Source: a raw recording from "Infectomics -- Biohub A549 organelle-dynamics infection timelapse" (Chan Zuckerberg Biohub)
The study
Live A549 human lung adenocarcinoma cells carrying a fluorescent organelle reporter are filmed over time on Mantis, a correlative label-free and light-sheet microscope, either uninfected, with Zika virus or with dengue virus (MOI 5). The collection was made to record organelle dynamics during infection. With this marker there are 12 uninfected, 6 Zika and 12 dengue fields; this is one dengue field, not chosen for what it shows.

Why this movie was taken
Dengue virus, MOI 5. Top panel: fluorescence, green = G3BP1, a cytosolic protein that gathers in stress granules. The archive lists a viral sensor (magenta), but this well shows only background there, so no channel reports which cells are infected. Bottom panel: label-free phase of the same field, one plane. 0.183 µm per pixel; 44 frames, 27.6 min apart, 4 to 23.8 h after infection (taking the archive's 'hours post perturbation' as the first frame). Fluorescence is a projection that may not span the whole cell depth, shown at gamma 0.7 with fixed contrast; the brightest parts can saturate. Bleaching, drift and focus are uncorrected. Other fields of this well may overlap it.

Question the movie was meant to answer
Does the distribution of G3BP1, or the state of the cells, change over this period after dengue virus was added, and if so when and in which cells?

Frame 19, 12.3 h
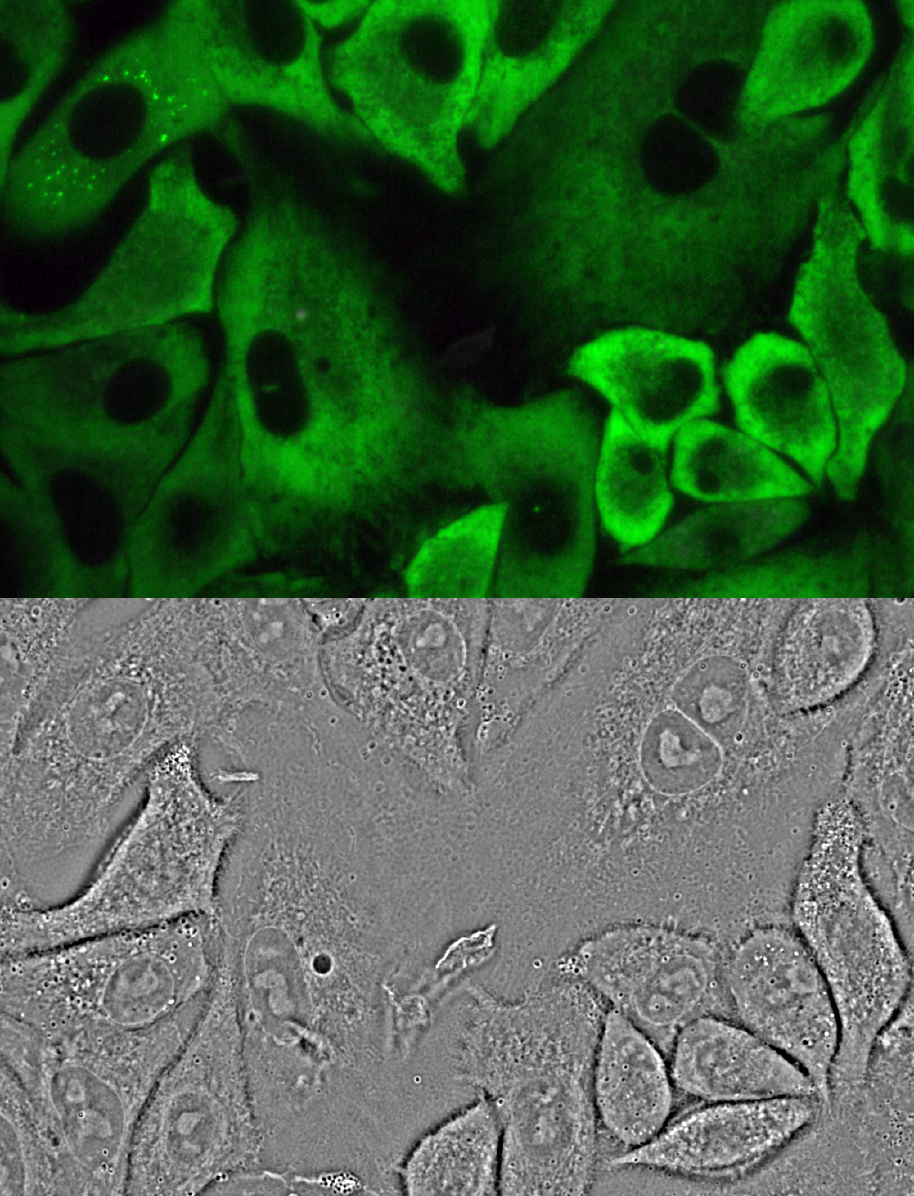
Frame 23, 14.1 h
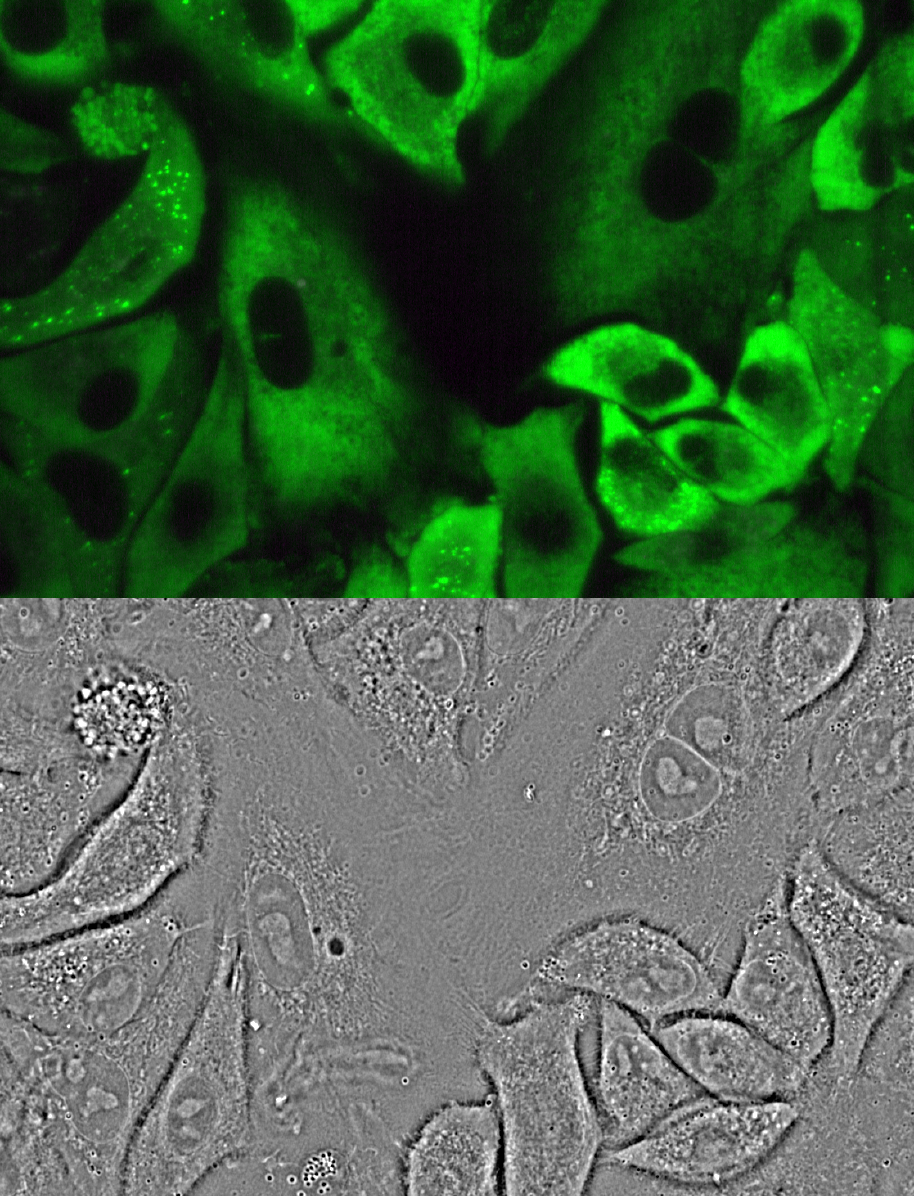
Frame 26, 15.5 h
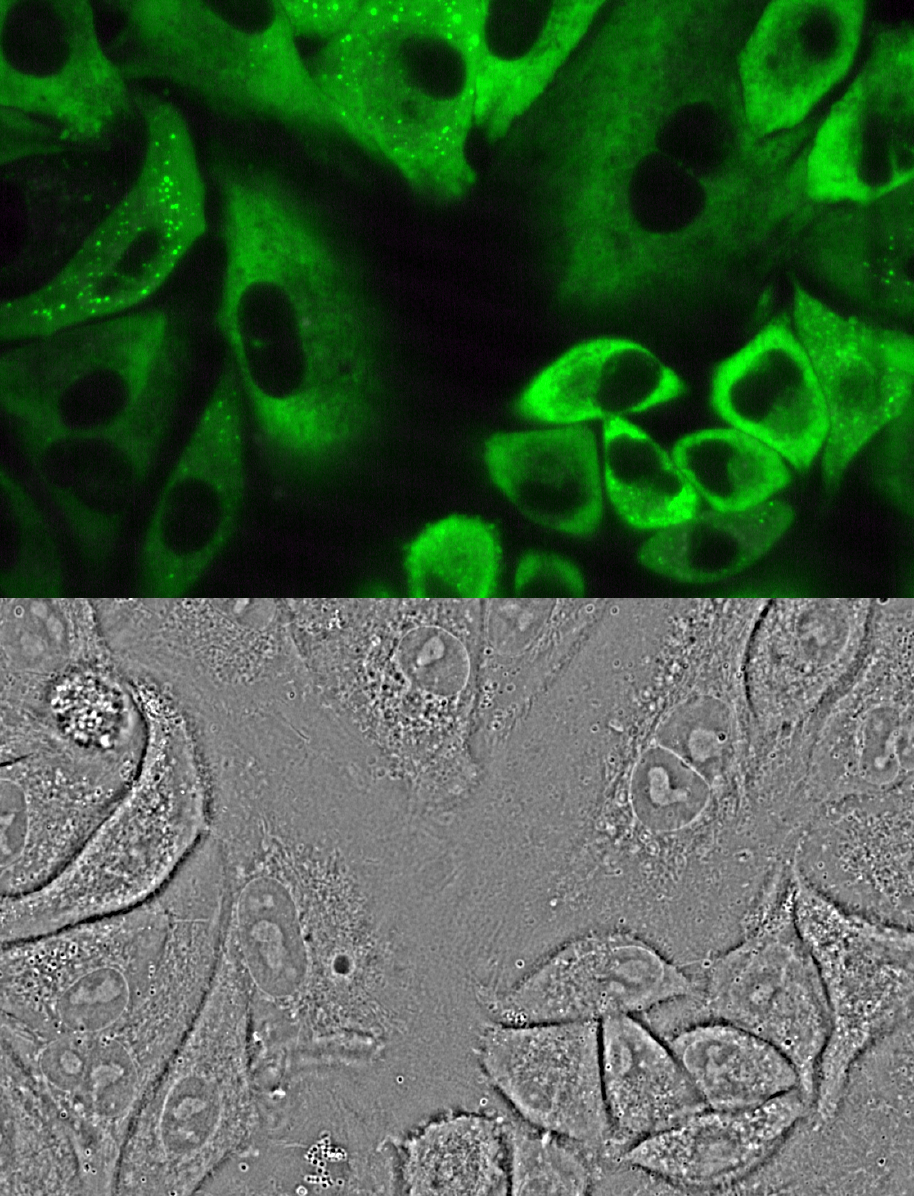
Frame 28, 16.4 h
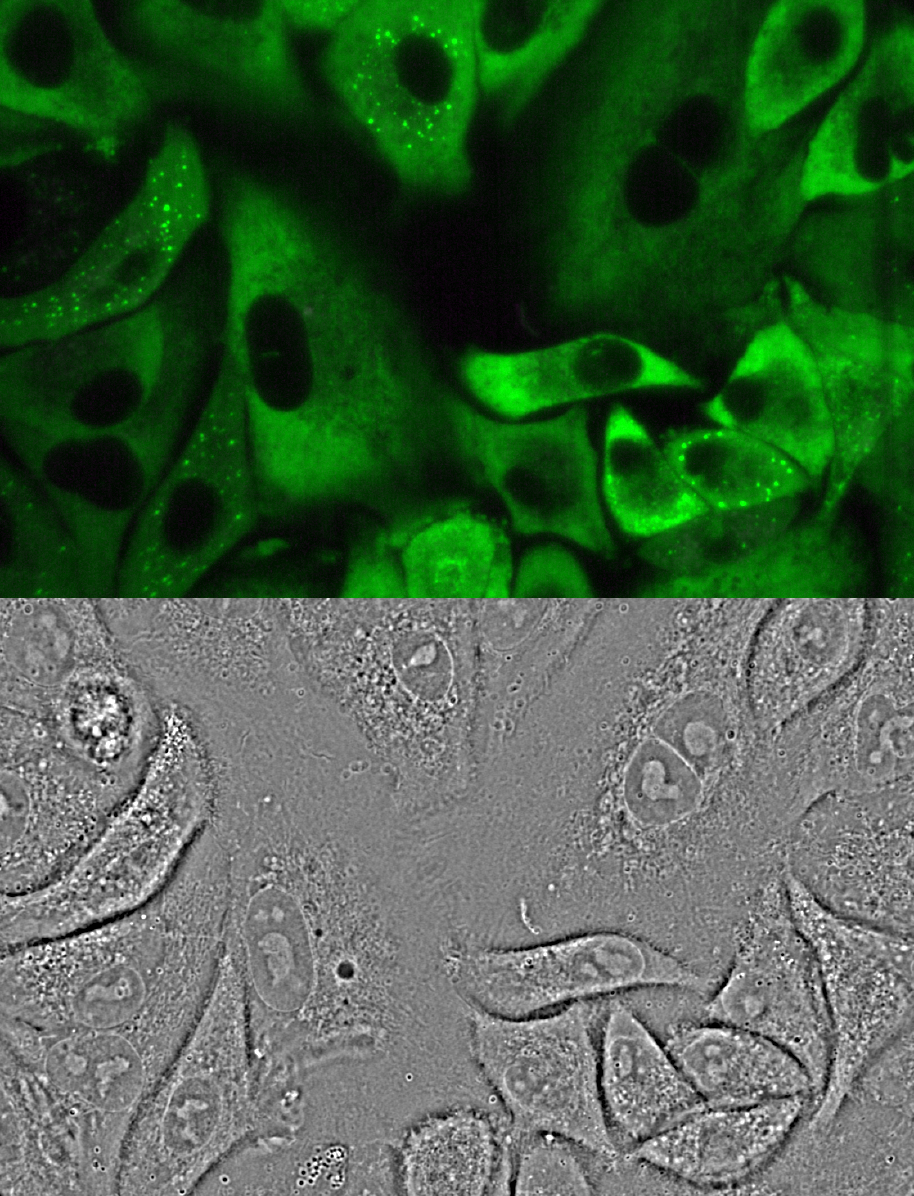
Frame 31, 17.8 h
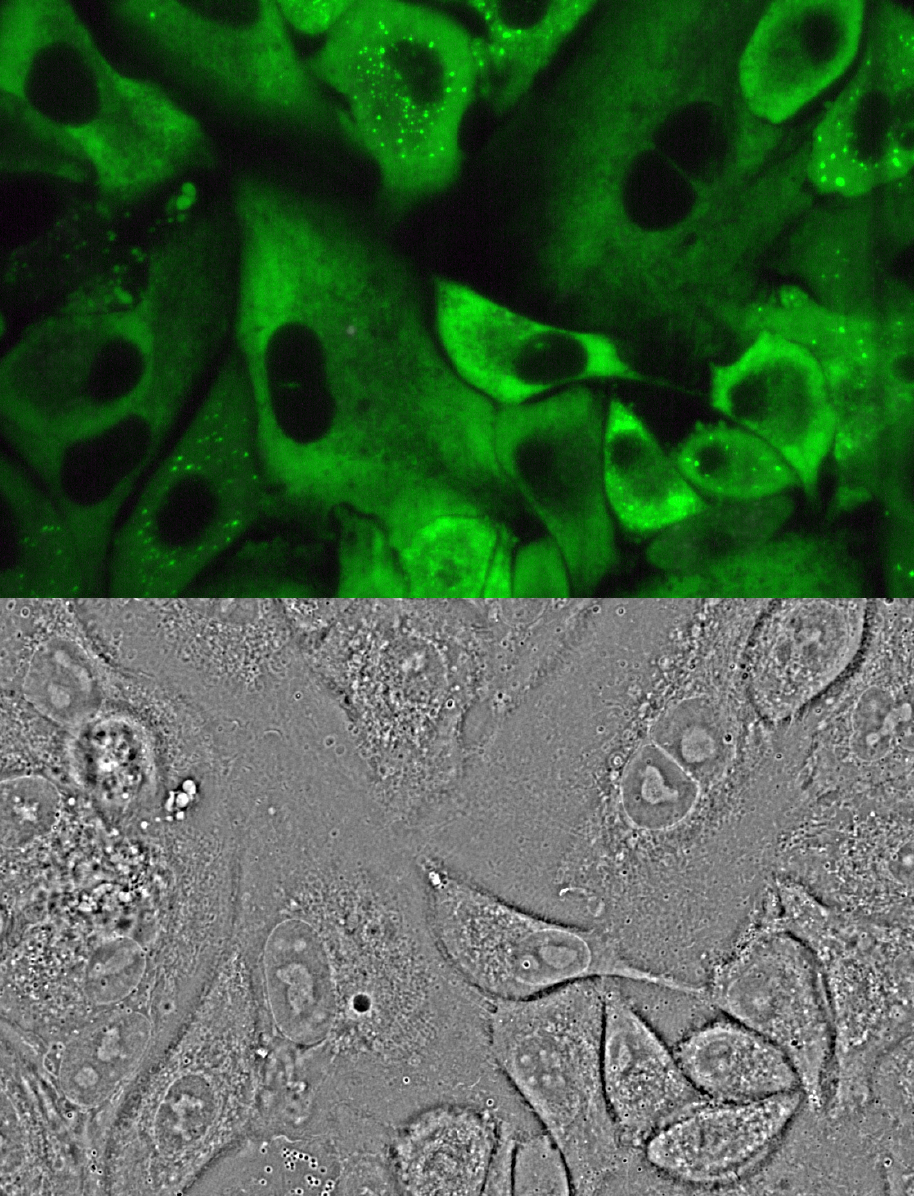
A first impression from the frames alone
G3BP1 condensation comes in pulses of about two hours, and one cell appears to pulse twice. The first responder holds puncta from 11.4 h and has few left by 13.2 h. The round cell gains granules by 18.7 h and is diffuse by 21.0 h. The very spread cell gains puncta by 22.0 h and they are sparse by 23.3 h. The lower-edge responder is punctate at 13.2-14.6 h, diffuse at 15.5 h and punctate again around 20.6-21.5 h. Three unrelated cells with different onset times and similar durations suggest a built-in timer, such as eIF2α phosphorylation reversed by induced GADD34, rather than steady accumulation of damage. Hepatitis C virus, also a flavivirid, is known to drive oscillating stress granules, whereas dengue is usually described as suppressing them. The timer is inference. Not every cell fits: the tall cell, the tapered lower-left cell and the wedge-shaped daughter hold puncta longer.

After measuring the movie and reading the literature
Stress-protein droplets come, go, once return
In a dish of lung cells given dengue virus, droplets of the stress protein G3BP1 dissolved again in two of nine followed living cells and clearly returned in one of them, but they lasted anywhere from about two to more than seven hours, so there is no sign of a fixed two-hour clock.

The proposed two-hour timer is not supported, and its mechanism cannot be tested here: the well has no readout of eIF2alpha, GADD34 or infection, and no full-depth stacks were available.

G3BP1 is normally spread through the cytoplasm and gathers into granules when translation stalls or viral RNA is sensed. I counted granules in nine cells from two fields of one well, all chosen because they formed granules. In two of nine, granules clearly dissolved while the cell lived. In one of nine they clearly came back.

In the main field the round cell gains granules at 18.7 h and is diffuse by about 21 h. A focus shift hides the moment of loss, but the cell is alive and still diffuse after focus returns. The other examples are weaker. The first responder loses over half its granules, then dies one frame later. The very spread cell's onset is hidden by blur and it is still declining at the end. The lower-edge cell, offered as the double pulse, is cut by the frame, blebs, and regains granules during the focus shift.

The clear recurrence is in the second field. A tall binucleate cell has granules from 10.9 to 13.2 h, almost none from 14.1 to 18.3 h, then 34-51 counted to the end at 23.8 h. Neighbours keep sharp granules in most frames of the gap, and phase over frames 15-35 shows no division or death. Yet its second episode lasts at least 5 h, and other cells hold granules for more than 4 and 7 h. That is the outcome the finding said would refute a preferred length, though nine chosen cells cannot give a distribution.

Caution is needed. The fluorescence is a projection that may miss depth. The detector lost most of the tapered cell's granules during the blur although they stayed visible, so a falling count alone proves nothing. The tall cell's gap rests on sharp frames seen by eye as well as on counts.

Granules rise late in all three other dengue movies opened, but not in two uninfected ones. There was no mock inoculum, so virus as the cause is likely but not shown.

The deposit has no paper. The nearest paper opened reports that dengue in Huh7 cells gave a few sporadically oscillating granules; oscillation and GADD34 reversal are described for hepatitis C virus. In A549 cells dengue activates RNase L, which makes small G3BP1 bodies and dismantles granules, so the puncta may not be classical stress granules. What is left as new is one A549 cell with two unequal episodes.

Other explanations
1) Focus or projection. The display is a projection that may miss part of the cell depth, so granules could leave the volume. About 50% for the lower-edge cell. About 10% for the tall cell: it was blurred at frames 22 and 27, but at 23-26 and 28-32 the field still had 105-192 spots and neighbours showed sharp puncta; raw stacks were not available to close this. 
2) Built-in two-hour timer. For: round cell and the tall cell's first episode. Against: at least 4 cells with longer episodes, including the tall cell's own second. About 7%. 
3) RNase L-dependent bodies instead of, or replacing, stress granules. For: small numerous round puncta in A549, with published dengue activation of RNase L there and RNase L shrinking granules. Not testable here; can coexist with the main explanation. About 40% that some puncta are these. 
4) Approach to death. True for 2 of 9 (first responder, spread cell in C_2_001000); not for the round and tall cells. 
5) Inoculum or handling stress. The uninfected wells got no virus or vehicle, so an effect of the inoculum is not excluded. About 10%.

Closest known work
Nearest opened: PMC5225315 (Roth 2017, passages). It says the authors had earlier found that dengue in Huh7 cells 'induced few sporadically oscillating SGs', citing Ruggieri 2012, and reports suppression of granules and eIF2alpha phosphorylation. Same: dengue, intermittent granules. Differs: Huh7; few granules. Left as new: one clean recurrence in a dengue-exposed A549 cell, with unequal episode lengths. 
PMC3873964 (Ruggieri 2012): not open, not read; its HCV oscillation and GADD34 reversal known here only through PMC4996823 (passages). 
PMC7008361 (passages): RNase L bodies and granule disassembly live in A549/U-2 OS after poly(I:C); no dengue movie in passages read. 
PMC8177694 (passages): dengue activates RNase L in A549; fixed cells. 
PMC13497286 (passages): live G3BP1 with MHV and SFV, granules form and dissolve; population means. 
PMC8857493 (abstract only): flavivirus granule disassembly through VCP-NPL4.

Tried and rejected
Low-threshold spot counts were dominated by noise and edges and did not separate dengue from uninfected; nor did the lowest cut of the second detector. The two higher cuts did. The cut was therefore chosen after seeing the data, and whole-field counts are not per cell. 
Measurements against my reading: the tapered control's counts fell from 17 to 4 at frames 34-36 although puncta remained visible, so a count drop alone does not prove dissolution; the spread cell's counts swing two- to threefold; fixed circles were used for several cells; C4 and C_2_000001 rose less (to about 114 and 129). 
Overlap test of C2 first frames: no strong match (0.15-0.19), but fields of one well are not independent. The lower-edge cell was rejected as proof of double pulsing. A compact daughter in main has granules near frames 28-30 and looks diffuse by 32: seen, not counted, and not in the 2 of 9. No uninfected cell was tracked individually; the C4 sensor was not used to time infection.

